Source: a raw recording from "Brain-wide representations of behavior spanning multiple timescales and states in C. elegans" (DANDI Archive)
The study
The authors record calcium in neurons across the head of freely crawling adult C. elegans while measuring locomotion and feeding with a separate camera. They ask how neurons represent behaviour, over which timescales, and how this depends on the animal's state.

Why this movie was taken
It is one of 38 worms in the collection, a baseline recording without stimulus, and the excerpt was not chosen for what it shows. The animal is a young adult of NeuroPAL strain SWF702. Spots are neuronal nuclei, not identified here. Left: GCaMP (brighter with more calcium) as recorded, turning with the head. Top right: the same, centred and rotated to hold the head roughly still. Bottom right: calcium-insensitive red nuclear markers, aligned alike; changes shared by both right panels are motion or focus. The 100 frames are volumes 147-246 of 1600, about 0.6 s apart, from 0 to 59.58 s. Each is a lightly smoothed maximum projection over depth, so overlapping nuclei merge; fast movement smears them. Pixels are 0.36 µm. Contrast is fixed; bleaching is uncorrected. The view may be rotated or mirrored. The behavioural record marks a reversal (backward crawling) from 15.1 to 32.5 s.

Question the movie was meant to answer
Does the GCaMP signal of any nuclei change, relative to the red markers, as the worm's behaviour changes, and if so which and when?

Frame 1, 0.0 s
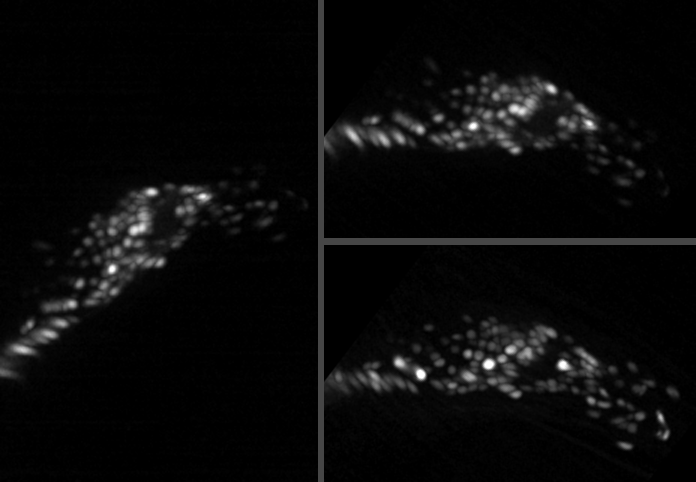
The head nervous system of this worm is a compact circuit in which sensory neurons, interneurons and motor neurons exchange signals through the nerve ring, a band of neurites around the pharynx. Most cell bodies sit in ganglia around it. The nucleus-poor gap between the anterior and larger posterior clusters is probably the ring, and the row trailing into the body is probably the start of the ventral nerve cord. When a neuron depolarises, calcium enters through voltage-gated channels, and nuclear GCaMP reports it with a lag of up to seconds. In other recordings, neurons such as AVA are active during reversals and others, such as AVB and RIB, during forward crawling. This excerpt tests whether such shifts accompany the coming reversal.

The worm is not yet reversing, and its head is bent at the neck. GCaMP is uneven: one nucleus in the posterior ganglia, a pair beside the gap and a few at the edges stand out. The brightest posterior one is not among the strongest red nuclei, so labelling or focus alone probably does not explain it, though one frame cannot separate high calcium from high GCaMP expression. Nuclei toward the body are streaked in both channels, indicating that this part was moving during the scan.

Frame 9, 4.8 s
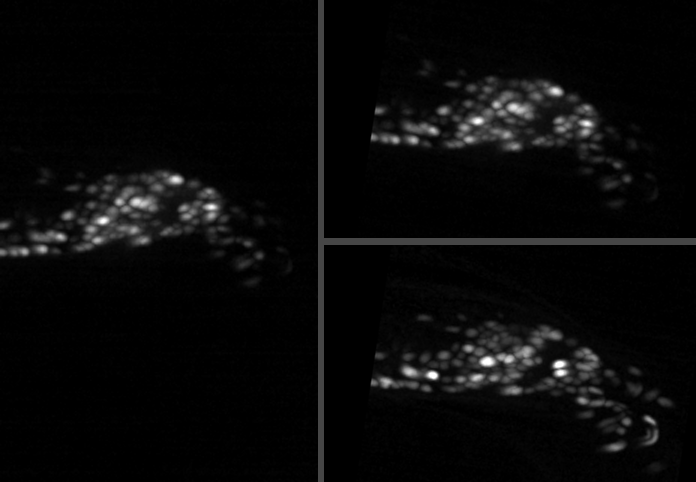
The worm swings its head through part of a bending cycle while its neck neurons keep a broadly steady calcium pattern. The head extends between 0.6 and 3.0 s, then bends sharply by 4.8 s toward the same side as at the start. Head and neck muscles contracting on one side while the other relaxes probably drive this. In other recordings, motor neurons such as SMD and RMD track such bends, but none can be identified here.

The ganglia deform with the tissue: nuclei crowd across the presumed nerve-ring gap as the head extends, and the gap reopens as it bends, in both channels, so this is mechanical or a change in view. The brightest posterior GCaMP nucleus, which lies well behind the gap, and the cluster just behind the gap remain prominent throughout. The posterior one keeps the same peak GCaMP in both head postures apart from a brief blurred volume at 3.6 s, so its activity does not follow the bend. No clear pre-reversal shift is visible about 10 s before the recorded onset.

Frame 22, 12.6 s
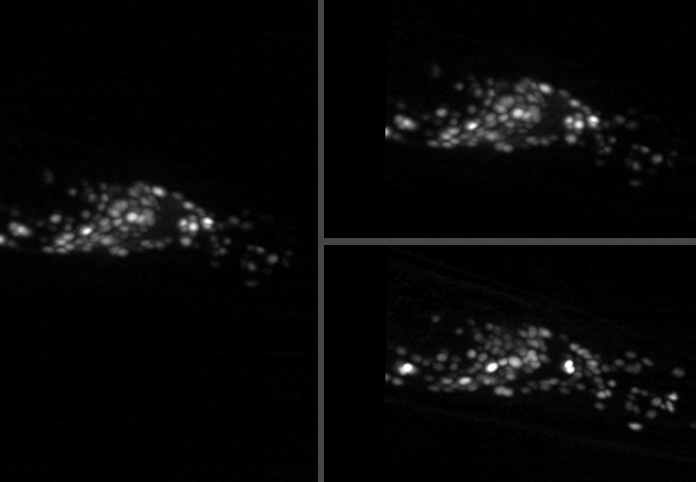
The worm is crawling forward and flexing its head as it approaches the recorded reversal, and most of its neck neurons keep their calcium state. It bends by 7.2 s, extends by 8.4 s, bends again by 11.4 s and partly straightens by 12.6 s, probably through alternating contraction of opposing neck muscles. A faint spot outside the head drifts tailward past it from 8.4 to 10.2 s; if it is fixed to the substrate, the head is advancing past it. At 10.2 s many nuclei repeat as beaded streaks along the body axis in both channels, so the tissue shifted lengthwise relative to the camera during that scan, from a lunge or a tracking-stage correction.

The prominent posterior neuron stays bright, standing out less only while the ganglia are crowded or smeared, then clearly again at 12.6 s as the presumed nerve-ring gap reopens. That suggests changing overlap more than calcium. One pair of neurons on the edge nearest the presumed nerve cord, just behind the gap, has faded by roughly a third since the start over steady red. It may be losing calcium left over from earlier activity. The bright GCaMP nuclei just ahead of the gap lie close to the strongest red ones, so overlap may contribute there. About 2.5 s before onset, no clear reversal-related shift is visible.

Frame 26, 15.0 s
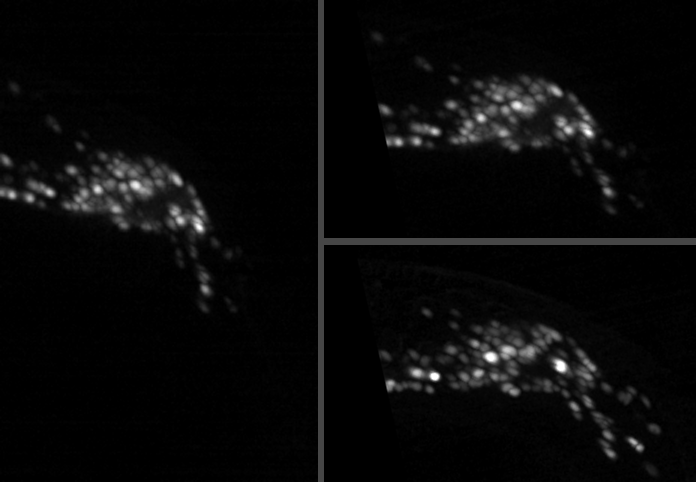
The worm ends its forward phase with a deep head bend, and no neuron shows a clear calcium change to match it. Its posture barely changes until 13.8 s. The head then curls quickly over the next two volumes, folding just ahead of the presumed nerve ring by 15.0 s, with streaked nuclei near the nose at 14.4 s. Neck and head muscles on the inner side are probably contracting while the opposite side relaxes. The anterior nuclei line up in rows and the ganglia tilt in both channels, so these are mechanical changes.

The prominent posterior neuron and the cluster ahead of the gap stay bright throughout. Some nuclei near the nose stand out more in GCaMP at 15.0 s, but their red counterparts also regroup there, so overlap could explain this. The volume lies only about 0.1 s before the recorded reversal onset. Backward-command neurons could already be depolarising, since the reporter's lag would hide a rise this recent.

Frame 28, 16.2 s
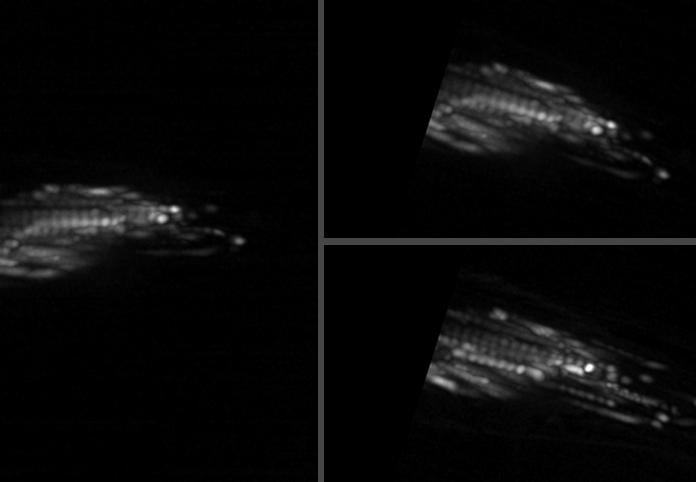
The worm switches into its reversal, and the first neuron to respond is the prominent posterior one, which starts to lose calcium as the animal changes direction. By 15.6 s, about 0.5 s after the recorded onset, it has dropped by roughly 40% from 14.4 s, although nuclei around it are round, its red counterpart is little changed and the cluster just behind the gap is as bright as before. A neuron that is active in forward crawling and is switched off at the change of direction would do this; because GCaMP decays slowly, its firing probably fell even faster.

The head is drawn back toward the body while the deep bend partly unfolds. At 15.6 s the ganglia look shortened along the body axis and the row of presumed nerve-cord nuclei is kinked, in both channels. This could be axial compression as movement changes direction, or distortion from motion during the depth scan. By 16.2 s the neck is straighter, the ganglia have shifted tailward, and nuclei repeat as long beaded streaks in both channels, as expected of fast lengthwise motion, though stage tracking may contribute. That smear makes the posterior ganglia uninterpretable at 16.2 s. Backward-command neurons such as AVA are probably depolarising, but reporter lag would hide an early rise.

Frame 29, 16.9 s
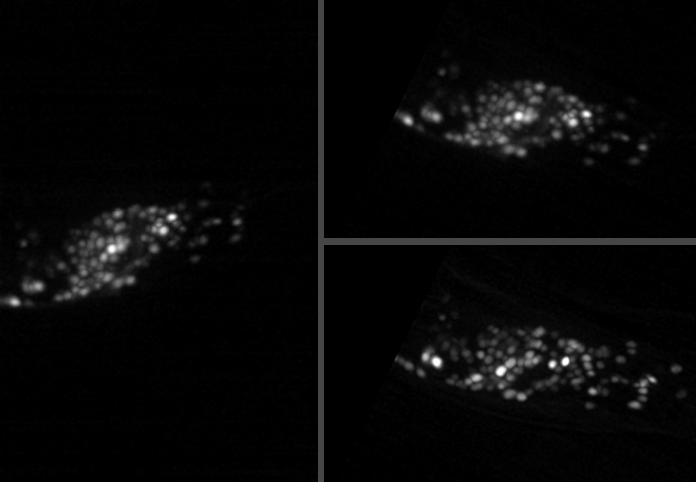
About 1.8 s into the recorded reversal, the worm's posterior neuron that was bright throughout forward crawling has gone dim. Nuclei are round again in both channels, so the head moved little during this scan and smearing cannot explain the loss. No nucleus at its place now exceeds its ordinary neighbours in GCaMP, while red nuclei there are still visible. A second neuron, on the dorsal edge just behind the presumed nerve-ring gap and bright since the start, has lost about a third of its GCaMP over unchanged red. Both behave as expected of neurons active in forward crawling and silenced when the animal backs up.

Other neurons did not switch off. One nucleus in the cluster just behind the gap is the brightest in the posterior ganglia, and the pair ahead of the gap persists. Near the presumed nerve cord, one nucleus toward the body is bright in GCaMP but modest in red; smearing at 16.2 s prevents dating any rise, so this could equally reflect steady calcium or high GCaMP expression. The neck is only gently curved, and the worm may have slowed briefly, or the tracking stage may have caught up with its backward motion.

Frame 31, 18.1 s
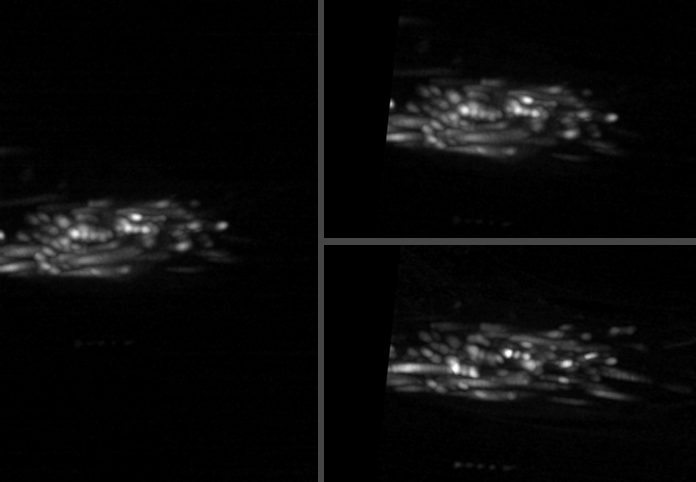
The worm keeps reversing, and its body probably slides backward quickly by 18.1 s, about 3 s after the recorded onset. A faint spot outside the head moves headward past the ganglia in both channels between 17.5 and 18.1 s, opposite to the tailward drift of a similar spot before the reversal. If it is a particle fixed to the substrate, the head is moving tailward past it. The neck straightens, and nuclei stretch into streaks along the body axis, more strongly at 18.1 s. Uneven streaking suggests that speed changed during the depth scan.

The posterior neuron that dimmed at onset does not reappear, though smearing limits that reading. The cluster just behind the presumed nerve-ring gap and the group ahead of it keep their GCaMP. The candidate near the nerve cord remains bright at 17.5 s with modest red signal, but smearing and the field edge prevent tracking it at 18.1 s. One nucleus toward the nose now stands out in GCaMP with moderate red signal. It may be gaining calcium, but it is also less smeared than its neighbours, so a single volume cannot establish a rise.

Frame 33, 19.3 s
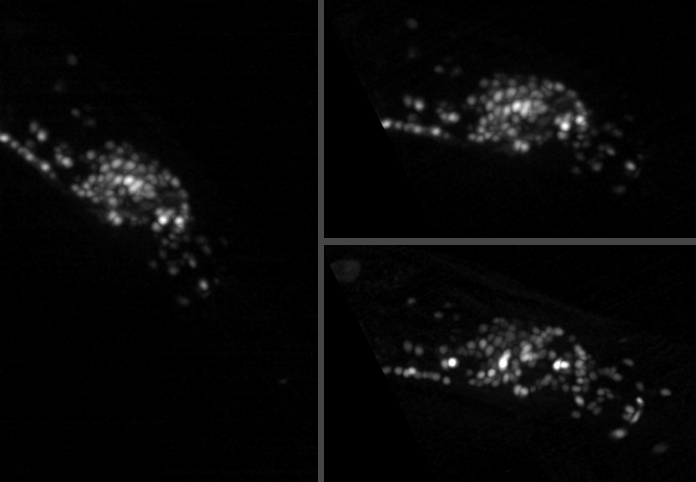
The worm continues to back up while its head bends toward the side of the presumed nerve cord, and two neurons on that edge begin to gain calcium about 4 s into the recorded reversal. This pair, just behind the presumed nerve ring, is roughly 1.5 times as bright by 19.3 s as just before the reversal, while its red signal hardly changes. The forward-bright dorsal-edge neuron has fallen to about half, and the forward-bright posterior neuron is still indistinguishable from its neighbours. The circuit therefore seems to be shifting from one set of neurons to another, more slowly than the movement itself, with reporter kinetics adding lag.

What is probably the same outside particle moves beyond the nose, so the animal still seems to be retreating past it. The bend starts by 18.7 s and is deep at 19.3 s, probably driven by neck muscles on that side contracting; it is ventral if the row of nuclei is indeed the cord. Nuclei become round again, so motion within the scan has eased.

The nucleus near the nose stays bright in GCaMP in all three volumes, so reduced smearing does not fully explain it, but it overlaps moderately red nuclei. The pair ahead of the presumed ring also persists. Several cord nuclei have similar GCaMP, which weakens the case for a single reversal-activated cell there.

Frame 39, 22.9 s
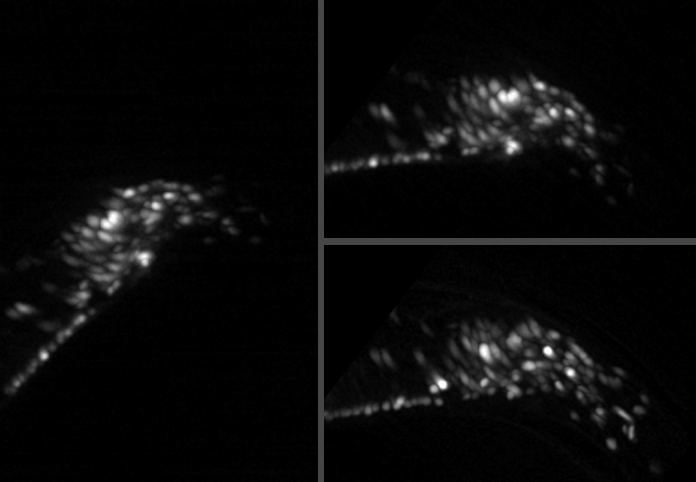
Calcium builds in several of the reversing worm's neurons while its head stays bent toward the presumed ventral side. The two neurons on the ventral edge just behind the ring continue to brighten, to more than twice their pre-reversal level by 21.7 s, over steady red; at 22.9 s they merge. A neuron on the dorsal edge, just tailward of the fading forward-bright one, becomes distinct at 20.5 s and stands out strongly by 21.7 s over weak red, so it is a separate cell with a reversal-related rise. In the cluster just behind the gap two neurons now form a merged bright pair, and a neighbour is starting to brighten. The posterior neuron that dimmed at onset stays dim.

The bend is sharpest around 20.5 s and eases by 21.7 s. The neck then turns fastest between 21.7 and 22.9 s, sweeping through roughly a right angle over the interval, with streaking in both channels. It is probably being drawn backward along a curved path as a body wave travels headward, with ventral muscles keeping the head bent. The nucleus near the nose fades in GCaMP after 20.5 s while red nuclei there remain visible, so its calcium may be falling, though overlap and smearing limit this.

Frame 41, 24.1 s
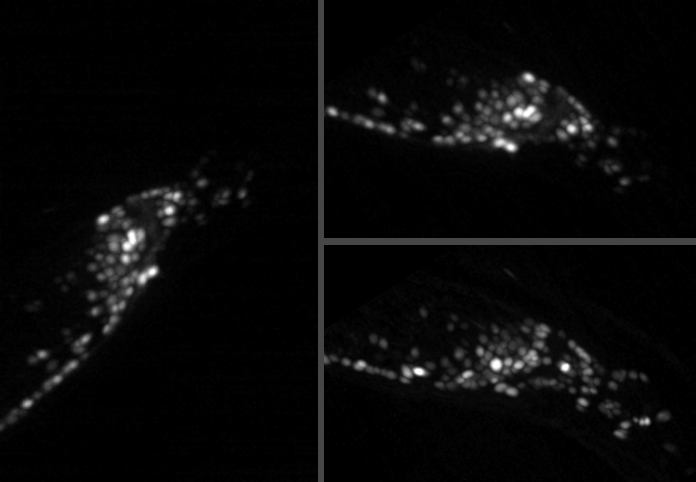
The reversing worm relaxes its ventral neck bend as the opposite curve appears behind the ganglia. At 23.5 s the presumed cord nuclei smear across the body axis in both channels while those ahead smear less, so the rear of the neck swings sideways first. By 24.1 s that region curves slightly dorsally while the head stays tilted ventrally, as expected if a backward-crawling wave is moving toward the nose.

With nuclei round again and the presumed nerve-ring gap open, the ventral pair resolves into two adjacent neurons, both now about three times their pre-reversal brightness over unchanged moderate red. They keep rising as the bend eases, which favours a link to the ongoing reversal over the bend. On the dorsal edge, the neuron that appeared at 20.5 s is still brighter over weak red, while its forward-bright neighbour nearer the gap is dim. The cluster just behind the gap is brighter than before the reversal, clearly ahead of the strongest red nucleus, so neurons there also appear to be gaining calcium.

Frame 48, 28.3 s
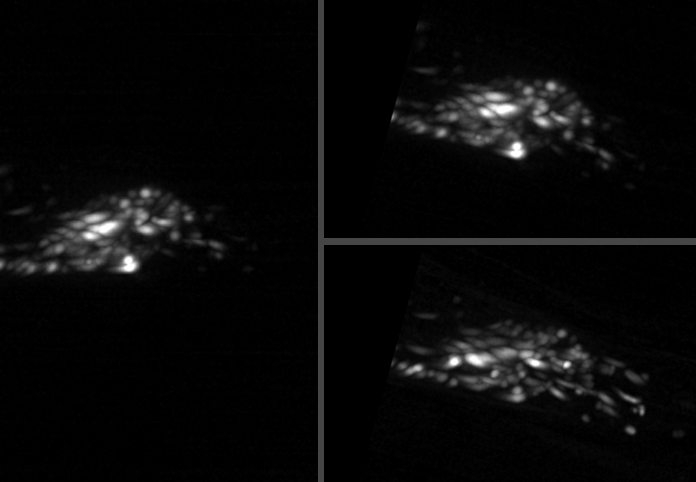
The worm keeps reversing, and its reversal-linked neurons approach their highest calcium. The ventral pair behind the presumed ring climbs steadily through 24.7 to 27.7 s to the top of the measurable range, over moderate red, so its true maximum cannot be read. A neuron in the cluster just behind the gap has also roughly doubled its pre-reversal GCaMP, and its neighbours are brighter than before. High ventral-pair signal through a dorsal neck curve argues against a simple ventral-bending explanation and favours the reversal, though head bending could still contribute. The steady climb over many seconds resembles AVA-type neurons, which in other recordings rise from reversal onset and peak near its end (PMC8439659). The reversal-active dorsal neuron passes its peak and dims from 27.7 s, so its activity is shorter than that of the pair.

The dorsal curve at the rear of the neck deepens to about 26.5 s. The head straightens against this curve, then the ganglia swing back into line with the body by 28.3 s while the nose tips ventrally again. The ganglia also shift tailward, taking much of the presumed nerve cord out of view, and streak in both channels at 26.5 and 28.3 s, consistent with bouts of faster backward movement.

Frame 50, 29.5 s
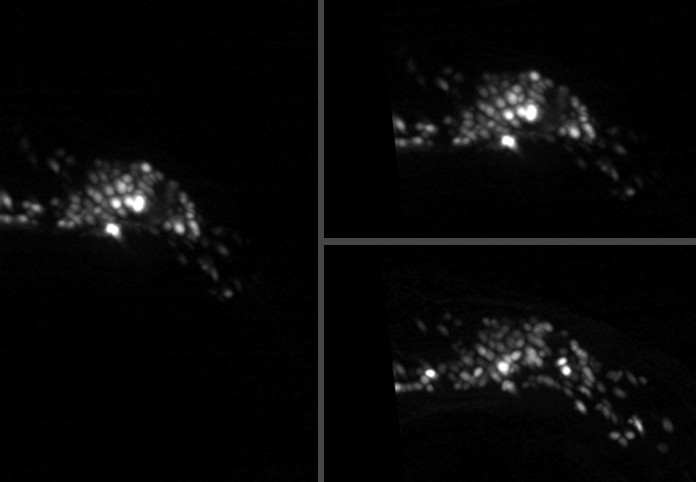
The reversing worm's motion eases and its head then folds into another ventral bend, about 3 s before the recorded end of the reversal. By 28.9 s nuclei are round in both channels, so the fast lengthwise movement during the previous scan has subsided. By 29.5 s the nose has swung further ventrally around the presumed nerve ring, probably as ventral head and neck muscles contract.

The two ventral neurons now merge in projection, but they remain among the brightest GCaMP signals over only moderate red. Red nuclei overlap similarly there, so neither overlap nor uneven smearing explains the contrast. This strengthens the case for sustained high calcium late in the reversal. It was already high at 28.3 s, before the bend deepened, though bending could contribute.

The cluster just behind the gap is also well above its pre-reversal GCaMP, so more than the ventral pair is engaged. The dorsal neuron that rose during the reversal still stands out, but below its earlier peak. The posterior neuron that was bright in forward crawling stays dim.

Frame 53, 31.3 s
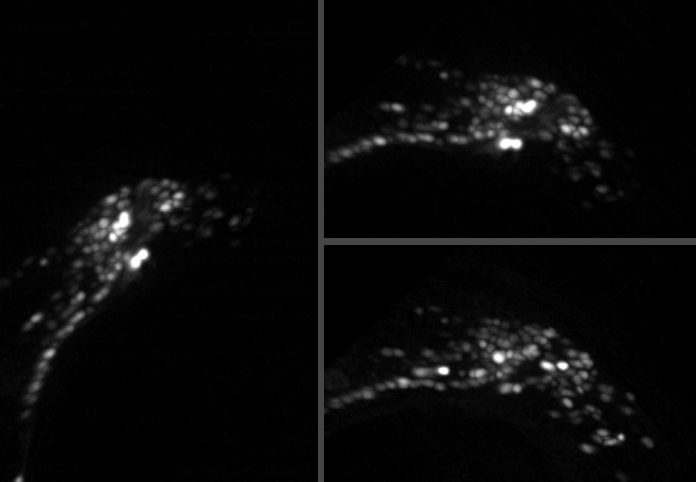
The reversing worm carries its ventral bend through the neck and front of the body, with about 1 s of recorded reversal left. The neck changes little until 30.1 s, then swings through more than 30° by 30.7 s. Nuclei on the outer side and at the rear of the neck streak in both channels, then are mostly round again at 31.3 s. The presumed nerve cord now lies along the inside of one broad curve, probably held by ventral muscle contraction.

The two ventral neurons separate again and are both intensely bright in GCaMP over moderate red. Because they stay bright when resolved and unsmeared, overlap is not the cause. They may be a left-right pair. Both exceed the measurable range, so whether they peak with this bend cannot be read; their rise began well before it, but a role in late-reversal ventral turning remains possible. In other recordings, neurons such as RIV and SMDV are active around such turns (PMC10617738, PMC8439659), but these cells cannot be identified here. The cluster just behind the gap is likewise near its highest, about 1.6 times its pre-reversal GCaMP relative to red. The two forward-bright neurons are at their dimmest.

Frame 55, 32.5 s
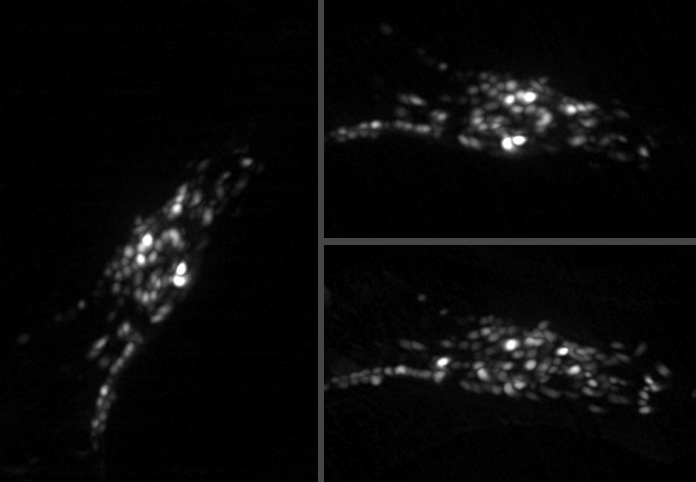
As the recorded reversal ends, the worm releases its ventral head bend and extends its nose. The head is still folded around the presumed nerve ring at 31.9 s, then opens within one volume to lie nearly straight at 32.5 s, while the nerve cord behind keeps a gentle ventral curve. Ventral head and neck muscles are probably relaxing as dorsal ones contract. Many head nuclei stretch lengthwise in both channels while cord nuclei stay rounder, suggesting fast head extension during the scan; the regrouping around the gap is therefore mechanical or a change in view.

The two ventral neurons stay intensely bright in GCaMP over moderate red throughout, so neither the end of backward movement nor the loss of the bend visibly switches them off yet. Nuclear calcium and GCaMP decay slowly enough to hide a drop in firing this recent, so this does not separate reversal from turning activity. The cluster behind the gap also keeps its raised GCaMP, now resolved into separate nuclei.

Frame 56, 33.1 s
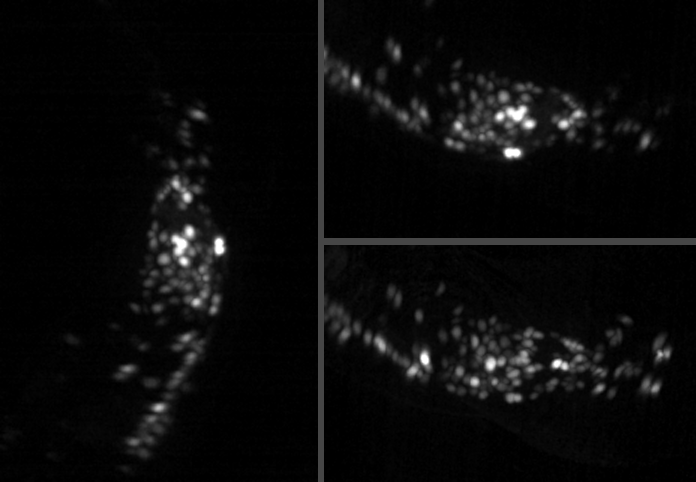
The worm swings its neck from a gentle ventral curve into a dorsal one within about 0.6 s of the recorded end of its reversal. Dorsal neck muscles are probably contracting as ventral ones relax, consistent with the switch to forward movement, though direction of travel cannot be read from these volumes alone. Presumed nerve-cord nuclei smear across the body axis in both channels, so the rear of the neck was moving sideways, while the ganglia are mostly round again and the presumed nerve-ring gap reopens.

The two ventral neurons stay intensely bright over moderate red even though the neck now curves the opposite way. Their high signal therefore does not track neck curvature instant by instant, although slow decay could still carry over from the reversal or ventral turn. Behind the gap, several nuclei of the cluster are bright in GCaMP, clearly more than their moderate red signal predicts. They had been brightening since early in the reversal, so this is not only sharper nuclei or regrouping: a group of neurons there has gained calcium along with the ventral pair. One neuron at the rear of the ganglia is newly conspicuous, but only as a candidate.

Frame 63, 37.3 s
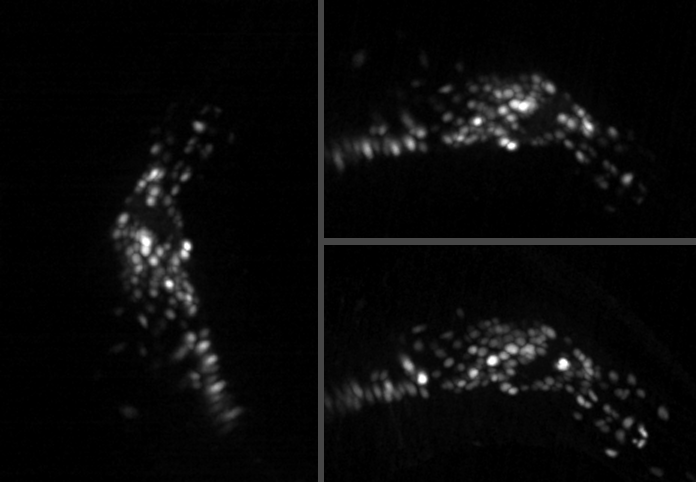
As the worm resumes forward movement, its forward-bright posterior neuron switches back on. It is still dim when the reversal ends, is visible again by 34.9 s, and regains its pre-reversal brightness by 36.7-37.3 s at the same place among the same red nuclei. Moderately bright red nuclei lie close, but red there was similar before the reversal. Losing its calcium at the change to backward and regaining it within about 4-5 s of the change back is good evidence of forward-related activity. The dorsal-edge neuron recovers more slowly, reaching about two-thirds of its earlier level by 37.3 s.

The ventral pair stays intense to about 36 s and has only begun to decline at 37.3 s, so it outlasts the reversal; slow decay of reporter and calcium fits this better than renewed activity. The cluster just behind the gap also starts to dim. A neuron at the rear of the ganglia, conspicuous from 33.1 to 36.1 s and weaker by 37.3 s over steady red, is a candidate for turn-related activity.

The dorsal swing carries the head far around by 34.9 s, then the neck turns back quickly. Lengthwise streaking in both channels at 36.1 s shows fast motion, and the head is folded ventrally just ahead of the presumed nerve ring by 37.3 s. Opposing neck muscles are probably alternating in forward undulation.

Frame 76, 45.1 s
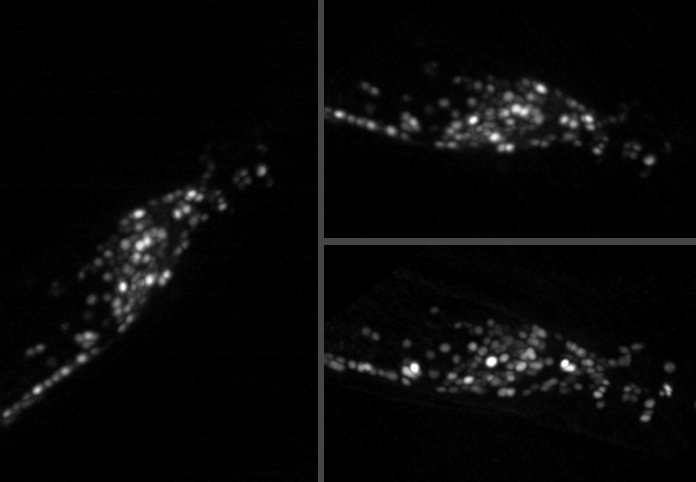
The worm's neurons settle back into a forward pattern as the head goes through a full bending cycle. The ventral pair loses its high calcium gradually, with no sharp step: it is still among the brightest signals at 38.5 and 39.7 s, well down by 42 s, and at 45.1 s unremarkable beside its neighbours but about twice its pre-reversal level, over unchanged red. It keeps falling as the head bends ventrally again at 42.7-43.9 s, further evidence against ventral-bend tuning. The cluster just behind the gap returns toward its earlier level over the same period. AVA neurons also decay slowly after a reversal in other recordings (PMC8439659).

The dorsal-edge neuron returns to full brightness by about 42-43 s, some 10 s after the reversal, and the posterior neuron stays bright. This slow dorsal recovery resembles RID, a single neuron of the dorsal ganglion that is low in reversals and takes about 10 s to rise after them (PMC5120884); position and timing fit, but the cell is not identified. A neuron beside the ventral pair also brightens steadily from about 38 to 45 s over steady red, to a level higher than before the reversal, so it may be gaining calcium with forward crawling. A nose neuron is bright from 39.7 s, with red nuclei there unchanged, and begins to fade by 45.1 s.

